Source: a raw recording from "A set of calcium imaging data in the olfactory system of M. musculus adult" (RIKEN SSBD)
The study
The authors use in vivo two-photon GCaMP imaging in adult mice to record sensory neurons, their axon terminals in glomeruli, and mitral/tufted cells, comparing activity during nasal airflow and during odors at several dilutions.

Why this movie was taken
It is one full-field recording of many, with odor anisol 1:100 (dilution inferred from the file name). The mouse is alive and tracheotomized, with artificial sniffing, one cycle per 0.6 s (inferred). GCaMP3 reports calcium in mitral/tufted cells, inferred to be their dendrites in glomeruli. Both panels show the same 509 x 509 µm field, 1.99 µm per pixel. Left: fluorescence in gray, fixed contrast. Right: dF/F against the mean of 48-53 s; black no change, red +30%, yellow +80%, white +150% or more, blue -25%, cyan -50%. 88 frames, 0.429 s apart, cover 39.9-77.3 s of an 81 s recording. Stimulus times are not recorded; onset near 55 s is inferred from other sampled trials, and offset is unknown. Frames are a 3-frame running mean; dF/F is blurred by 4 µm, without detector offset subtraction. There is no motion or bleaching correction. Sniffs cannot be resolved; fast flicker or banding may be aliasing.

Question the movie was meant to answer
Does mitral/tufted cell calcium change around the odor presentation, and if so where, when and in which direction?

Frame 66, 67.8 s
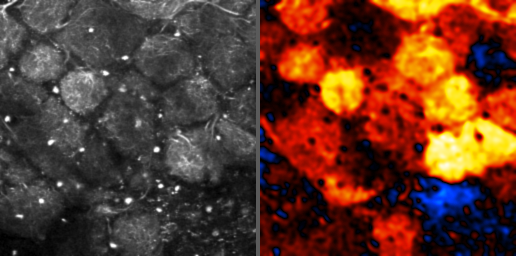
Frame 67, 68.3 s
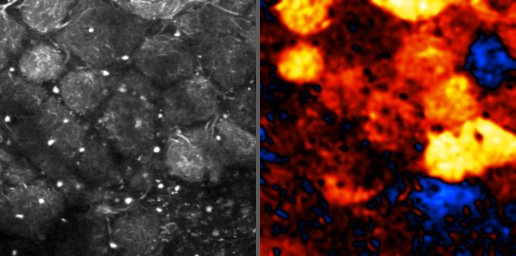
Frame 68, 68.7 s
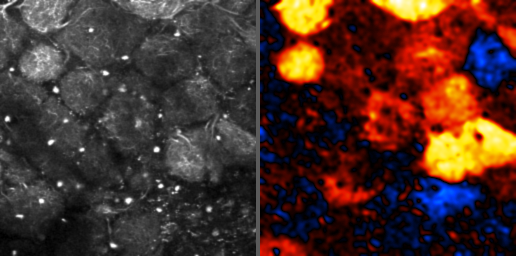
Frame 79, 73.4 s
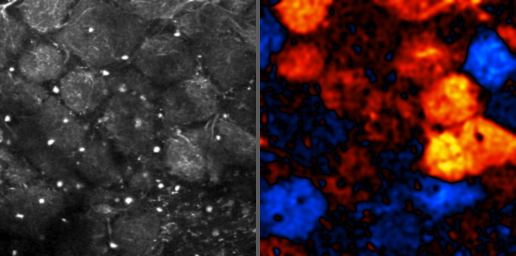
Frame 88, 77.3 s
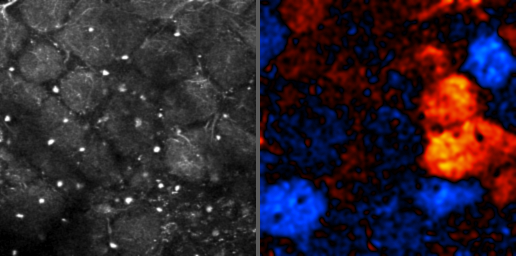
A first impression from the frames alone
A nearly pure odor-offset glomerulus beside an on-and-off glomerulus. Seen: the corner tufts stay within about 11% of reference during anisole, then rise from about 67.4 s to nearly 100% and fade over about 8 s. The round neighbor has a brief onset peak near 100%, falls to about 20%, and rises again to about 80% at offset. Per the notes, both patterns recur in two other anisole trials. Known: strong odor can silence highly sensitive sensory neurons by depolarization block, and interneurons can inhibit tufts. Inference: the round glomerulus fits block, which allows a burst as concentration rises and another as it falls. The corner glomerulus has no onset burst, so it fits release from inhibition better. Two different mechanisms may produce rebounds at the same moment.

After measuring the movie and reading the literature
One odor hub fires only when odor leaves
In three of three recordings of what looks like the same spot in a mouse smelling anisole, 1 of 19 measured glomeruli barely changed during the odor and roughly doubled its signal when the odor apparently ended, while the glomerulus just below brightened at both the start and the end.

What causes this response was not tested: no axon recording, dilution series, drug or blank was available. What follows is a confirmed pattern and a ranked guess.

A glomerulus gathers the dendritic tufts of mitral and tufted cells that listen to one receptor type. Most glomeruli here brighten when anisole arrives near 55 s, and several fall at 67.5-68.3 s, the likely end of odor. The corner glomerulus does the reverse: 4-11% above reference late in the odor, then 94%, falling to half in 3.9 s. The round glomerulus below jumps to 97%, sags to 23%, and rises again to 79%.

Both patterns return in 2 of 2 other trials: corner offset 87 and 113%, round onset 58 and 137%, round offset 76 and 95%. Of 19 regions, 4 rise at offset in every trial and only the corner lacks a clear onset. Shift stays below half a pixel, and gray and color panels agree. The running mean could hide a very brief onset burst but could not make the offset rise. These are repeats of what looks like one field, not independent animals.

The corner's small onset rise is mostly haze. Its tuft texture, scored with a pattern learned from the other trials, dips slightly below the pre-odor level early in odor in 3 of 3 trials, while a 10% spike-in was recovered. It climbs above baseline before offset in 2 of 3, not in Anisol_1. That favors something holding the tufts down (inhibition, about 50%), but mean fluorescence does not fall and another texture test was inconclusive. Block or direct inhibition of the sensory neurons could remove resting drive too. A one-rule model fitted partly, but predicted 22-32% corner onset against 9-13% measured.

The first reader's 'two different mechanisms' is therefore not required. The round pattern does not demand block either: mitral/tufted glomeruli whose responses rise and then fall with dose have been explained by inhibition.

The source paper was not found, and its Fig. S4 may show these trials. The phenomenon is known in kind: OFF responses in 2% of responding glomerular regions, and distinct, anticorrelated ON and OFF patterns in mitral/tufted dendrites, with release from inhibition proposed. What is left is one neighboring pair, pure OFF beside ON-and-OFF, stable over three trials. Axon terminals and tufts of these two glomeruli across dilutions, with a blank switch, would decide the matter.

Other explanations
1. Depolarization block of highly sensitive sensory neurons, in both glomeruli (about 25%). For: the most sensitive receptor would emerge later and longer at offset, and the corner peaks later and decays slowly; a fast rise within one 0.6 s sniff could leave no visible burst; blocked neurons would also lose resting drive, so a dip is possible. Against: no corner burst in 3 of 3 trials, though a very brief one cannot be excluded. An ad hoc model with one dose rule fitted the corner (R2 0.90-0.94) and round less well (0.77-0.89), and predicted 22-32% corner onset where 9-13% was measured and too small a round onset; it has 13 free parameters and cannot separate block from inhibition.
2. Anisole directly inhibits these sensory neurons, which rebound (about 15%). For: needs no burst and fits the dip. Against: no axon data.
3. Valve, airflow or other end-of-trial cue (about 8%). For: no stimulus trace, no blank. Against: a switch presumably also occurs at onset, when the corner barely responds; only 4 of 19 regions rise at OFF.
4. Motion, focus or display artefact (about 2%). Against: shift at most 0.4 px, stable puncta, sharp tufts, three repeats.

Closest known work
NEAREST, PMC13066794 (opened): two-photon GCaMP6f imaging of mitral/tufted dendrites in glomeruli of awake mice. Same: distinct glomerular sets respond to onset and offset, ON and OFF patterns are anticorrelated, and release from inhibition is proposed. Differs: other odors, 5 s pulses, population analysis; no passage read picks out an ON+OFF glomerulus beside a pure OFF one. Left as new: only this neighboring pair and its repeatability over three trials of one field.
PMC3578271 (opened): mouse juxtaglomerular imaging; OFF responses in 3% of responding cells and 2% of 91 responding glomerular regions. Same: OFF glomerular regions. Differs: mainly interneurons; OFF regions only counted in what was read.
PMC11908152 (opened): mitral/tufted glomeruli often rise then fall with concentration, more so in sensitive ones, explained by inhibition. Differs: no offset analysis found; model omits temporal dynamics.
PMC6397952 (opened): mitral/tufted cells selective for concentration increases or decreases. Differs: no glomerular imaging in the passages read.
PMC7335155 (opened): antagonism in sensory axons; no match for offset or block.

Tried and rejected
Motion or focus change, saturation or duplicate frames: rejected. Onset bump as a true tuft response: rejected as its main source, by a held-out template with spike-in, haze and round-glomerulus controls. Processing: the 3-frame mean (1.3 s) can shrink a very brief onset burst and smear times by about half a second, but cannot create a rise near 100% lasting several seconds; the 48-53 s reference cannot, since the gray panel agrees; the excerpt ends at 77.3 s, before full recovery. Baseline-texture test for suppression: inconclusive. Shared-concentration model: too flexible to decide, and overpredicts the corner onset. Source paper not found by search; a guessed id, PMC13178380, was not in the collection.

